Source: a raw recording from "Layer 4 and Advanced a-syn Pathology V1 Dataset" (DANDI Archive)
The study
Alpha-synuclein preformed fibrils, which seed Lewy-like aggregates, were injected into mouse primary visual cortex (V1). Neuronal calcium was then imaged in vivo, in layer 4 at 3-6 months and in Thy1-jRGECO1a mice at an advanced stage (11-13 months).

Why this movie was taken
It is one of many recordings collected to follow V1 activity, not chosen for what it shows. Live Thy1-jRGECO1a mouse 1258, 12 months after injection; whether it got fibrils or was a control is not stated. The run is labelled DG, read as drifting gratings; stimulus times are not stored. Two-photon imaging of jRGECO1a, a red calcium indicator in excitatory neurons that brightens when they fire and does not label aggregates. Left: fluorescence, fixed contrast. Right: same field, dF/F above each pixel's 30th percentile in this clip, black 0% to white +29%; fine speckle is noise, embossed edges are tissue motion. 150 frames, 0-59.6 s, 0.4 s apart (four 10 Hz raw frames averaged), from raw frames 723-1322 of 1500. Frames were rigidly aligned and smoothed in time and space, so brief or faint events may be blunted. Scale not recorded; the picture may be rotated or mirrored.

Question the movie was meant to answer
Which cells or structures, if any, change in brightness during the run, when, and are changes isolated or shared across the field?

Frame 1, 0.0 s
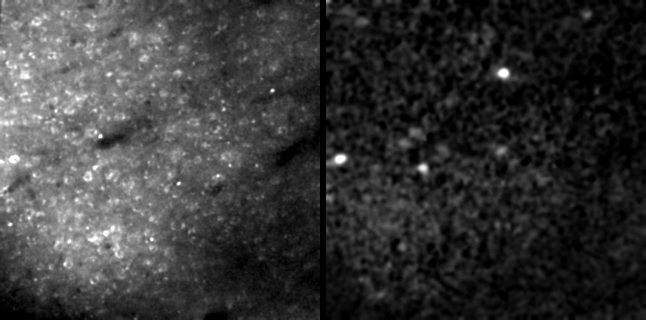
Excitatory neurons of the mouse visual cortex are being filmed here through their own calcium. When a cell fires, voltage-gated channels admit calcium, jRGECO1a binds it and brightens, then dims over roughly a second or less as calcium is pumped out, so sustained brightness implies repeated spiking. Many somata appear as rings because the indicator fills the cytoplasm and is largely kept out of the nucleus, while unlabelled blood vessels probably make the dark elongated gaps. The small steady puncta could be neurites in cross-section or indicator accumulated in lysosomes, as reported for jRGECO1a in other work; they cannot be read as synuclein aggregates.

In V1, neurons typically respond to particular grating orientations, so a stimulus should recruit selected cells, whereas arousal or synchronous network activity would involve many. The run tests which pattern appears in this cortex a year after injection, with treatment unknown.

At the start activity is sparse: three widely separated spots stand well above their own baseline, one matching a bright ring-shaped soma at the field's edge, with a few weaker ones near the central vessel. Most labelled neurons sit near baseline, and the surrounding neuropil shows no shared rise. Whether a grating is on is unknown.

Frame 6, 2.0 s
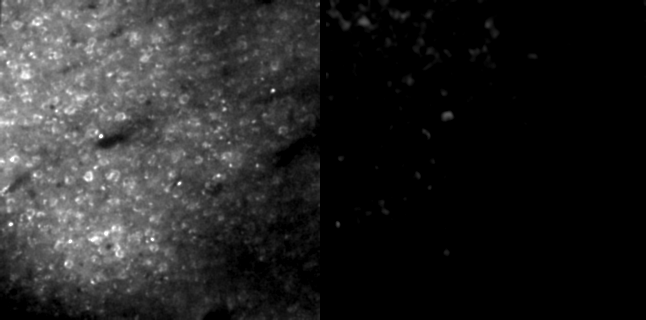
The early active neurons fall quiet while others brighten, then a shared signal rises and collapses. The edge soma and its strong upper counterpart stay bright through 0.8 s and are still above +20% at 1.2 s. The upper one drops almost to baseline by 1.6 s and the edge soma by 2.0 s, as expected when spiking stops and calcium is cleared. Around 1.2 s a different scattered set brightens, including a close pair on the far side of the field, while somata and neuropil rise together in the upper-left region by about a tenth. This could be common synaptic drive from a grating or arousal.

By 1.6 s the opposite, lower-right side is below baseline, and by 2.0 s nearly the whole field is. A synchronous lull in network activity could do this, but so could a tilt or axial movement of the brain, since the drop is graded across the field. The somatic rings look crisper mainly because the diffuse light between them falls, so they do not decide it. Zero is clipped, so the depth of the fall is hidden and neuronal silencing cannot be assumed.

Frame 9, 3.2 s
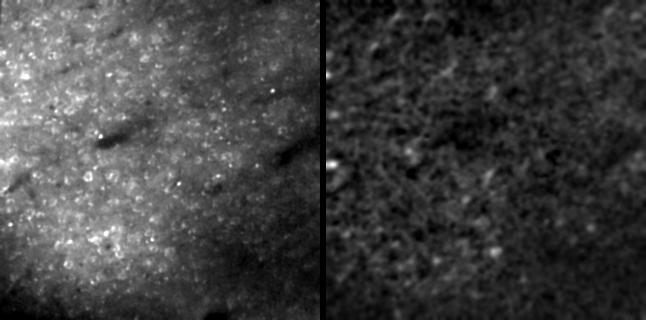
The shared signal recovers from its dip and overshoots: baseline is regained first in the upper-left tissue at 2.4 s, then as a patchy mesh over much of the field at 2.8 s, and nearly everywhere by 3.2 s. The rise fills the space between somata and is weaker around the central vessel. Synchronous input to axons and dendrites could produce this, since neuropil sums many processes. The somatic rings look softer again, but mainly because the diffuse light around them has returned; their own contrast changes little, so no clear change of focal plane is shown. The tissue did slip sideways slightly during the dip, which points to some brain movement without showing that it caused the loss of light.

A few changes look more local. The soma beside the central vessel stays up through 2.4 s, then fades into the background. In the lower part of the field, one spot emerges at 2.4 s and persists, while a neighbour strengthens from 2.8 to 3.2 s. These could be individually active neurons, but their rise with the recovering tissue makes that tentative.

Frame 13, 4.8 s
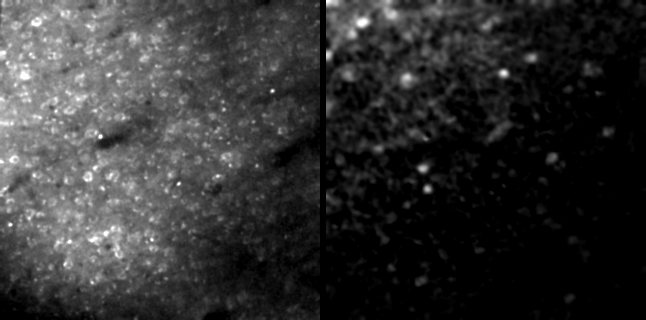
Two neighbouring neurons in the upper field fire in a staggered sequence, then the shared upper-left/lower-right pattern of the earlier dip returns. The first soma brightens at 3.6 s and is gone by 4.4 s; the second appears beside it at 4.0 s and remains up at 4.8 s. The second is the upper-field neuron that was active at the start, now firing again about 4 s later, and the left-edge soma brightens weakly with it at 4.4 s. Because the neighbours rise and fall separately while the surrounding neuropil barely changes, each probably reports its own spiking.

At 4.4 s the upper-left neuropil rises with several somata, including a bright ring near the corner, and a close pair appears below the central vessel, one of which was also active at the start. By 4.8 s the lower right has dropped below baseline, yet these spots stay bright. The same graded drop as before suggests a recurring event, either movement of the tissue or common synaptic input.

The two lower-field spots noted earlier fade by 4.0 s, as does one at the left edge, so their activity remains uncertain.

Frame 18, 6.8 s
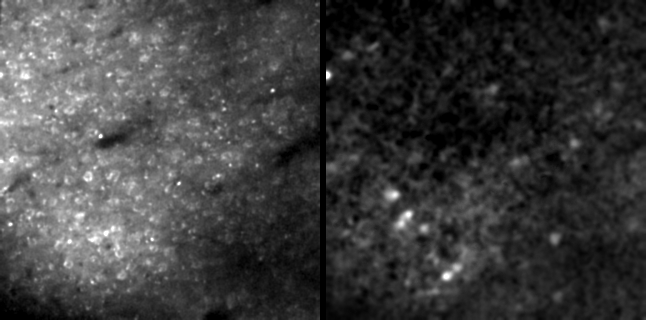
A field-wide fall again gives way to a recovery, with one neuron rising ahead of its surroundings. By 5.2 s almost all the tissue is below baseline, and the pair below the central vessel fades, disappearing by 5.6 s. A single lower-field soma then emerges at 5.6 s, while its surroundings are still depressed. It strengthens at 6.0 s, is still up at 6.4 s and merges into the raised neuropil by 6.8 s. That early start favours a brief bout of spiking over a shared optical change.

Recovery starts in the upper field at 6.0 s, spreads nearly everywhere by 6.4 s, and is strongest in the lower and right tissue by 6.8 s. Movement or shared network activity could drive this cycle; the somata keep their own contrast through it, so a large change of focal plane is unlikely. A lower-left cluster brightens from 6.4 to 6.8 s to about +25%, well above its neuropil, which suggests local co-activation. However, it appears during the recovery, so a small shift in the plane of focus could contribute.

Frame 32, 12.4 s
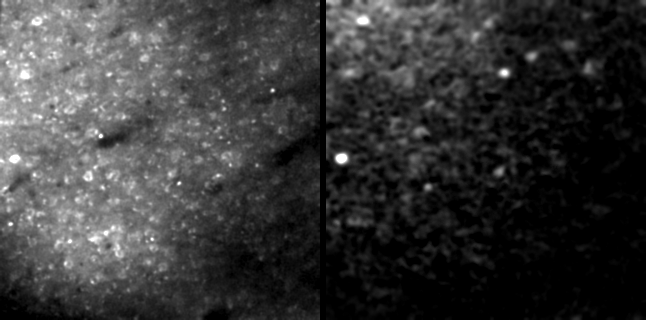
The left-edge and upper-field neurons fire together in two separate bouts, extending a rhythm of about 4 s. Both brighten by 8.4 s, are back near baseline by about 10 s, and are bright again by 12.0-12.4 s. At 8.8 s the upper tissue is depressed and the lower tissue raised; by 12.4 s that gradient has reversed. Brightening in both tissue states makes refocusing an unlikely cause, so repeated spiking is the better reading. The regular spacing favours a recurring stimulus or behavioural drive over unrelated spontaneous bursts. No field-wide fall follows the 8.4 s bout, so the two neurons can fire without the tissue event.

Other cells keep their own timing. A soma below the central vessel accompanies the first bout strongly but barely rises in the second, and a lower-left neuron is bright from about 9.2 to 10.8 s and almost gone by 11.6 s. The earlier lower-left cluster has largely faded by 7.6 s although its neuropil stays above baseline, making local co-activation somewhat likelier.

After an even, quiet phase at 11.6 s, the upper-left rise and lower-right fall return with a bright soma near the corner, which may mix movement and activity.

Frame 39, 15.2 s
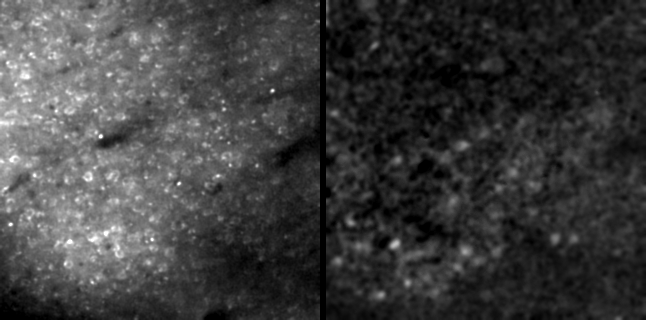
The left-edge and upper-field neurons end their second joint bout as the field-wide fall returns. The left-edge soma is still bright at 12.8 s, but by 13.2 s it is an ordinary, in-focus ring, which fits calcium clearance after spiking better than loss of focus. The upper-field soma fades over the same interval. The bright soma near the upper-left corner lasts slightly longer and is gone by 13.6 s.

Meanwhile the lower-right tissue drops below baseline first and almost everything follows by 13.2 s, when the lower right has lost more than a tenth of its light and the upper left about half as much. Baseline is back by 14.4 s, and the lower and right neuropil rises. The same graded fall each time suggests one recurring event, but movement and shared network activity are not separated by it.

One upper-field neuron brightens at 13.6 s against the depressed field, then fades through 14.8 s while its surroundings recover, so it probably fired briefly. In the lower right, a soma bright at 14.4 s weakens as a neighbour appears by 15.2 s. That staggering suggests separate firing, though a small shift in focus could contribute to these and to the lower-left spots.

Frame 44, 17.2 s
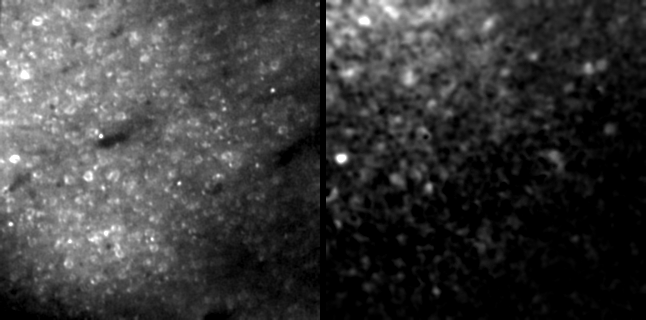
The left-edge and upper-field neurons fire strongly together for a further bout while the rest of the cortex shows no matching rise. Both somata are faint at 15.6 s and bright by 16.0 s, although the surrounding tissue is falling toward baseline. The upper cell holds through 16.8 s and is weak by 17.2 s as its neuropil rises; the left-edge cell is strongest around 16.4-16.8 s and still bright at 17.2 s. Sustained brightness through both tissue states fits repeated spiking followed by calcium clearance. Their shared onset, again about 4 s after the last, points to a common drive such as a grating rather than coincidence.

The upper-left rise and lower-right fall return from 16.8 s, with a soma near the upper-left corner and a right-side pair brightening at 17.2 s. These somata follow the tissue event closely, so their own firing is less certain. The lower-left spots fade with the general drop, leaving them ambiguous, and a paired bright-dark edge beside the central vessel points to motion.

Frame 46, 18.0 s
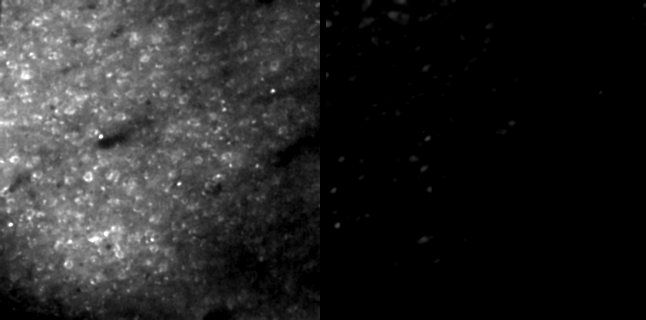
The left-edge neuron's bout ends as another graded fall sweeps the field. Its soma drops from strongly bright to weak by 17.6 s and is barely above baseline at 18.0 s, yet still appears as an in-focus ring. Because it loses far more signal than nearby cells over the first 0.4 s, it has probably stopped spiking and is clearing calcium, with the shared drop exaggerating its fall. A soma below the central vessel holds up through 17.6 s before fading, so its timing differs, though brief firing is only a possibility.

The remaining upper-left neuropil signal shrinks by 17.6 s and is almost gone by 18.0 s, as are the corner soma and right-side pair. The rings remain in place with their contrast intact while the diffuse light falls, so neither a small axial movement nor a real drop in neuropil activity can be excluded. The faint spots left at 18.0 s are mostly stretched in the same oblique direction, suggesting some sideways tissue motion too, so they should not be counted as newly active neurons.

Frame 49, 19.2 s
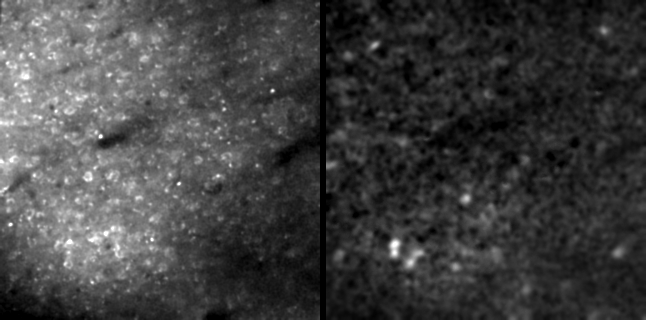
A small group of neurons in the lower left brightens as the cortex returns to baseline. The field is still mostly depressed at 18.4 s; two close spots stand out by 18.8 s, and by 19.2 s both are stronger and each looks double, probably several adjoining somata or processes. They rise far more than the neuropil around them, to nearly +30% in the brightest, as locally co-active cells would. The upper spot is the lower-left soma that also brightened around 15 s, but the cluster near 6.8 s was made of different cells. This group therefore does not light up at every recovery, which makes simple refocusing less likely, although activity locked to whatever moves the brain remains possible.

A soma below and to the right of the central vessel goes from faint at 18.8 s to distinct at 19.2 s, along with weaker isolated spots near the upper-right and lower-right edges; brief firing is possible. The obliquely stretched spots merge into the recovering background by 18.8 s, supporting their reading as tissue motion. The left-edge neuron stays quiet.

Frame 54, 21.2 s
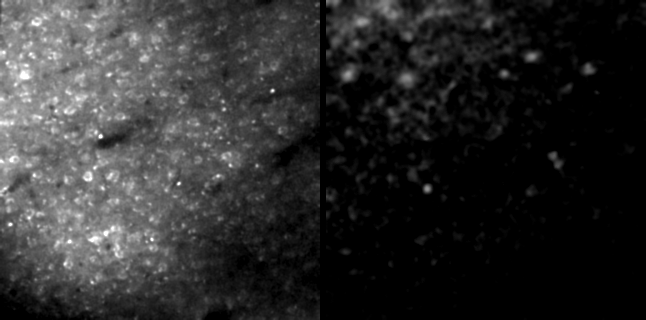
The left-edge neuron and an upper-field neuron fire together again, the same pair that switched on near 16.0 s. Both stand out by 20.0 s, while much of the left and upper tissue is near or below baseline. They then follow separate courses: the left-edge soma dims by 20.8 s although its neuropil has risen, while the upper soma stays strong until 20.8 s and is weak by 21.2 s. That fits spiking and calcium clearance better than refocusing. The pair's bouts peak near 0.4, 4.4, 8.4, 12.4, 16.4 and 20.4 s, a spacing of 4 s, with the left-edge cell weak at 4.4 s. Such regularity favours a repeating external drive such as a grating cycle, though movement may share that rhythm.

The lower-left group weakens sharply by 19.6 s, while the soma below and right of the central vessel fades only at 20.0 s, so they have different timing. From 20.8 s the upper-left neuropil rises with several somata and a right-side pair; by 21.2 s the lower right has collapsed, in the pattern of the earlier tissue events.

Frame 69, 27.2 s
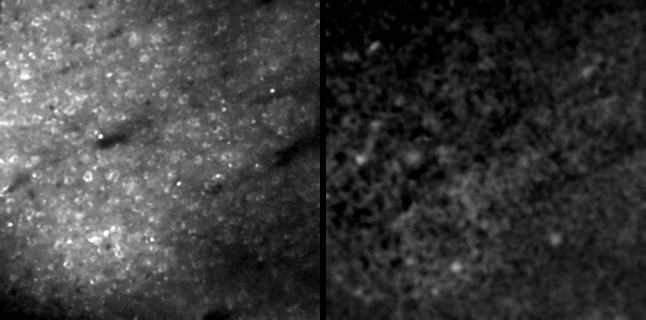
The left-edge and upper-field neurons fire again on their 4 s rhythm, well separated from the tissue around them. The left-edge soma is silent at 23.2 s, strong at 24.0 s while the upper-left neuropil is depressed, weaker at 25.2 s although that neuropil has risen, and gone by 26.4 s. The upper cell rises with it, peaking near 24.4 s. In another recording of this same field, made as a spontaneous run, neither cell shows this rhythm, which strengthens the case for a drive tied to the grating run.

The tissue repeats too: fall by 22.0 s, lower-right recovery by 23.2 s, upper-left rise around 24.8-25.2 s, fall again and recovery by 27.2 s. The upper-left somata, right-side spots and spot below the vessel from 21.2 s largely return at 25.2 s. Firing and tissue event therefore often share a cycle, yet the pair fired near 8.4 s with no fall after it.

Other neurons break that pattern. A lower-field soma bright at 23.2 and 24.0 s is absent at 27.2 s, while two near the central vessel stand out against the fall at 26.4 s and fade as neuropil recovers, suggesting brief spiking.

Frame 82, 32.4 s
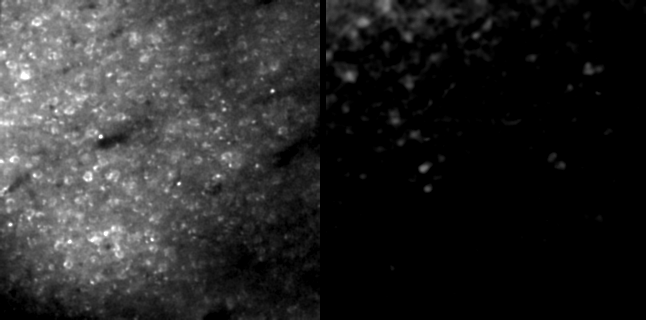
Several neurons now take turns firing, while the shared tissue signal stays comparatively weak. The left-edge soma brightens at 28.0 s beside a neighbour, outlasts it through 28.8 s and is near baseline by 29.6 s. The upper-field neuron fires with it, is strong at 28.0-28.8 s and fading by 29.6 s. This is another joint bout at the 4 s spacing, and again no field-wide fall follows it. Neither cell fires in the next cycle, at about 32 s, so the drive skipped or failed to recruit both.

As the upper cell declines, a right-side neuron climbs, peaks around 30.8 s while the upper tissue is depressed, and is lost by 31.6 s. A soma just below the central vessel then stands out alone at 31.6 s. These separate time courses favour independent spiking over refocusing.

By 32.4 s the upper-left rise and steep fall elsewhere return although the pair stays silent. The tissue event and the pair's firing can therefore each occur without the other, so neither simply produces the other. No comparable upper-left rise appears between 25.2 and 32.0 s, so the shared cycle is less regular than the neuronal one.

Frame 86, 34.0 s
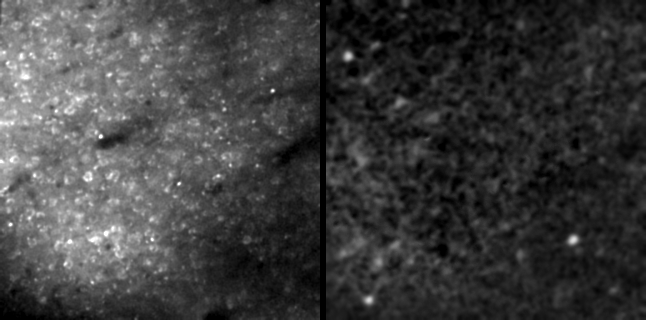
Three widely separated neurons become active together as the tissue recovers from another field-wide fall. One near the left edge in the upper field, one in the lower right and one at the lower-left margin are all faint at 33.6 s and strong by 34.0 s, rising far above their neuropil. Near-simultaneous spiking under a common drive could explain this. The lower two might be helped by a small shift in focus as the tissue recovers. The upper cell is the safer case, because tissue around it is still among the least recovered and the nearby soma bright at 32.4 s has dropped below baseline. It lies well above the rhythmic left-edge cell, which is silent here, so it is a different neuron.

Before this, the pair below the central vessel separates: one soma is almost gone by 32.8 s, while the other persists alone against the depressed field and fades through 33.2 s. Their unequal decay suggests individual calcium signals on top of the shared drop. The upper-left rise collapses within 0.4 s, while the rings keep their contrast until the diffuse light returns, so movement and a real neuropil lull both remain possible.

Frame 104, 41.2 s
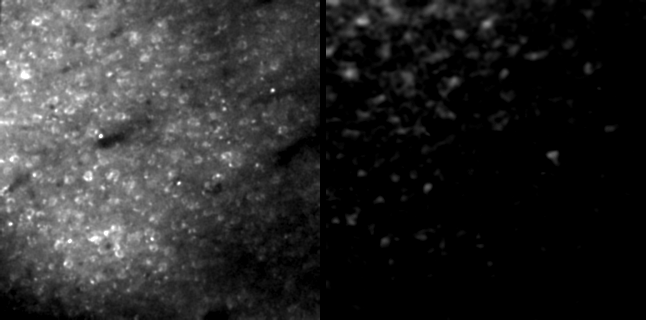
The left-edge and upper-field neurons fire together again, so the skipped beat near 32 s was a pause rather than the end of the rhythm. Both are bright at 36.4 s while most tissue is below baseline, exactly two 4 s cycles after their bout at 28.4 s, and no field-wide fall follows. The upper cell returns at 40.0 s and the left-edge soma follows at 40.4 s, later and weaker, so they remain coupled but are recruited unequally.

A lower-right neuron is bright at 34.0 s, absent at 35.2 s, back by 36.4 s, strong through 38.8 s and silent by 40.0 s. It keeps its own course through both fall and recovery, so the 34.0 s signal was probably spiking, not refocusing.

A lower-left group brightens strongly at 37.2-37.6 s and then decays unevenly: the brightest soma is gone by 38.4 s while one beside it lasts to about 40 s. It is not the group seen at 19.2 s. A neighbouring soma appears at 40.0 s against depressed tissue, favouring local firing. By 41.2 s the upper-left rise and lower-right collapse return, in the pattern of the earlier tissue events.

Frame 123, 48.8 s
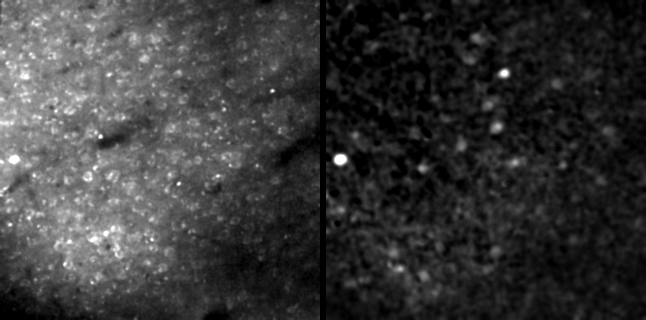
The left-edge and upper-field neurons fire together twice more, at 44.8 and 48.8 s, so the roughly 4 s rhythm and their coupling have largely recovered. At 44.8 s the upper cell is the stronger; at 48.8 s both are intense, and the left-edge soma stands out even in the raw fluorescence, probably from more spikes or a moment nearer its peak. The upper-left tissue is raised at the first bout and depressed at the second, so refocusing is an unlikely cause. A repeating stimulus remains plausible.

Another neuron, in the lower field, behaves differently: faint against the depressed tissue at 42.4 s, very bright at 43.6 s and gone by 44.8 s, it probably fired one strong burst. A soma just above the central vessel is briefly active at 42.4 s, and another to its right at 46.4 s, both during field-wide falls. Several somata right of the vessel join the pair at 48.8 s, while most neurons stay near baseline, consistent with selective recruitment.

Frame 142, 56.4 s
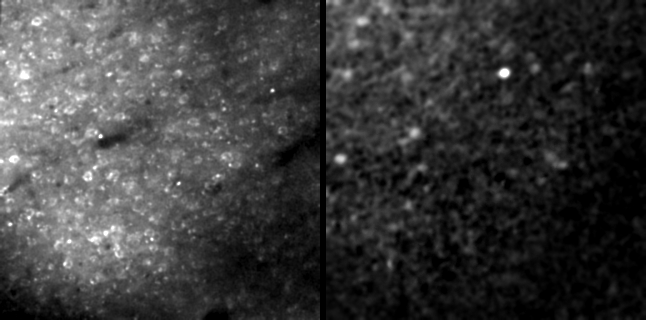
The upper-field neuron keeps the 4 s rhythm while the left-edge neuron follows with variable strength. Both are quiet by 50.0 s, so even the left-edge cell's very large signal was largely cleared within 1.2 s. The upper cell fires strongly again from 52.0 s; its partner gives only a short, weak signal that peaks at 52.4 s and is fading by 52.8 s. By 56.4 s both are up, but the left-edge soma is weaker than at 48.8 s. A shared drive that recruits each cell to a different degree, such as a grating cycle, fits this. No field-wide fall follows the 48.4 or 52.4 s bout.

Lower-field neurons take turns. One soma active at 50.0 s persists at 51.2 s as its neuropil falls; an adjoining pair or elongated soma brightens from 52.8 s and is still up at 54.0 s, alongside two others, and these are lost by 55.2 s. Another lower-left soma fires as they fade, from 54.0 to 55.2 s. This staggering makes brief spiking likely.

By 56.4 s the upper-left rise and lower-right collapse are back, with a soma beside the central vessel brightening too.

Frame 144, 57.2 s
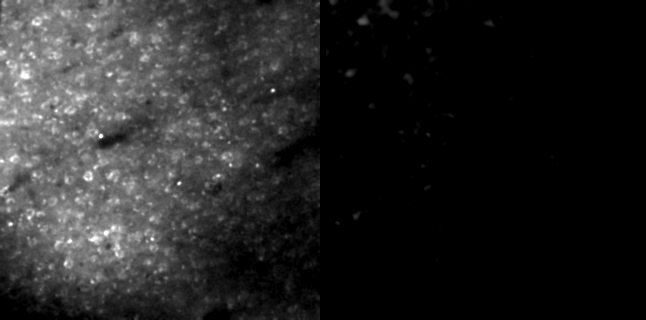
The upper-field and left-edge neurons end their latest joint bout as the shared signal falls across almost the whole field. The upper soma is still bright at 56.8 s, although the tissue around it is already near or below baseline, so its calcium signal outlasts the local drop. By 57.2 s it is below baseline too. The left-edge soma weakens and disappears over the same 0.8 s. Spiking has probably stopped and calcium is being cleared, but the last 0.4 s of loss is steep enough that the shared fall must be exaggerating it.

The fall sweeps from the lower right toward the upper left, where a few somata hold a weak signal longest. As before, the somatic rings keep their contrast while the diffuse light between them is lost, so a large change of focal plane is unlikely; a small movement or a real drop in neuropil signal could each do this. A soma below the central vessel strengthens at 56.8 s as its surroundings drop, then fades, so brief firing is possible. The small, irregular signals left at 57.2 s are too weak to count as new activity.

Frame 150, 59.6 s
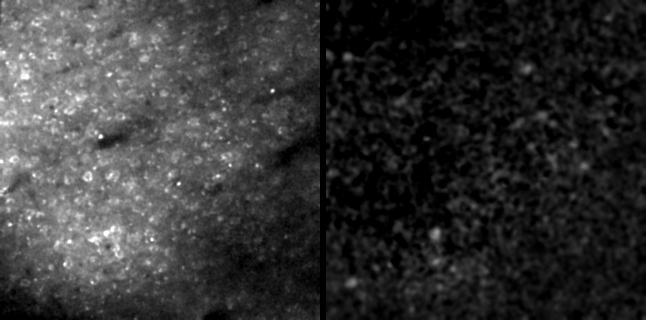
The cortex returns to baseline from the latest field-wide fall, while a few neurons change on their own schedules. An upper-field soma and one just above and right of the central vessel emerge at 57.6 s, strengthen by 58.0 s, and fade by 58.8 s as the surrounding neuropil rises. That opposite course favours brief spiking. A lower-field soma visible only at 57.6-58.0 s is weaker evidence.

The tissue recovers first in the upper field, then broadly by 58.8 s, with the right and lower neuropil highest afterwards and the upper-left corner still low. The tissue slips sideways again during the fall and recovery, so movement accompanies the event, though its share of the brightness change is unknown. Another lower-field soma holds steady from 58.8 s, and an upper-left one weakens by 59.6 s; modest firing is possible.

The rhythmic pair's next bout, due near 60.4 s, falls outside the clip. Overall, selected neurons fire, the pair in 14 of 15 cycles of 4 s, over a shared tissue signal whose neural and movement parts are not separated. A stimulus-locked response is likely, but without stimulus times it is not proved, and no synuclein effect can be assigned.

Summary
Excitatory V1 neurons report their spiking here through calcium: spikes admit calcium, jRGECO1a brightens, and the signal fades as calcium is cleared. Most neurons stay near baseline while a few fire in bouts lasting about a second or two. The most regular are an upper-field and a left-edge neuron, far apart. The upper-field soma peaks every 4 s, near 0.4, 4.4, 8.4 s and so on to 56.4 s, missing only the cycle at 32 s. The left-edge soma fires in the same 14 of 15 cycles, but its strength varies and is low at 4.4 and 52.4 s. A soma below the central vessel often joins them. Other neurons take turns, such as a lower-field cell at 43.6 s, and different lower-left groups brighten at 6.8, 19.2 and 37.6 s.

Beneath this, neuropil and somata rise in the upper left, and within about a second the whole field falls, most in the lower right, before recovering. This happens in 10 of the 15 cycles. The tissue often slips slightly sideways with it, so movement takes part. Somatic rings keep their contrast while the diffuse light between them falls by about a tenth, so a large refocus is unlikely; a small axial shift and shared synaptic input both remain possible.

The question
The movie answers this largely. Changes are both isolated and shared. Isolated somatic events are clearest in the upper-field and left-edge neurons: both are bright at 0 and 12.4 s, in different tissue states, and neither stands out at 19.2 or 59.6 s. They fire with no field-wide fall near 8.4, 28.4, 36.4, 48.4 and 52.4 s, and the fall at 32.8 s comes without them, so their signal is not a by-product of the tissue event. The lower-left group at 19.2 s is local but less secure, because it appears during recovery.

The shared change is shown by the upper-left rise and lower-right loss at 12.4 and 41.2 s, against the more even field at 0 s. Its neural share cannot be separated from movement. A 4 s stimulus cycle is likely, because the rhythm is absent from a spontaneous run of this same field and a weaker 4 s component appears in other grating runs. Stimulus times are still missing, so tuning cannot be assigned, and with treatment unknown neither can a synuclein effect.

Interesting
1. Two distant neurons share a 4.0 s rhythm with variable relative strength, and skip the same cycle. They probably have similar visual tuning and follow the grating cycle, with the skipped cycle perhaps a blank or an ineffective direction; a common behavioural drive is the alternative. I am confident they recur together and fairly confident the run drives them. Aligning raw traces to grating onset and direction would test this.

2. The tissue event usually peaks within about a second of the pair's bout, as at 20.4 then 20.8 s, but each occurs without the other. An event with almost the same spatial pattern also occurs once in the spontaneous run, so it does not need a grating. A startle-like or other body movement, sometimes triggered by the stimulus, could explain it; in mouse V1, even sound-evoked activity can be predicted from small body movements (PMC9905016). Recurrence is clear and the cause tentative. Running and pupil records, plus a calcium-insensitive marker and rapid z-stacks, could separate brain motion from activity.

3. Adjoining lower-left somata or processes brighten together at 19.2 and 37.6 s, then decay unevenly, but the two groups are different cells. Different local ensembles may be recruited on different cycles, or local excitability may be raised, while a small focal shift remains possible, so confidence is low to moderate. Motion-corrected volumetric imaging could test co-firing, and phospho-synuclein staining of the same cells, with controls, could test any relation to pathology.

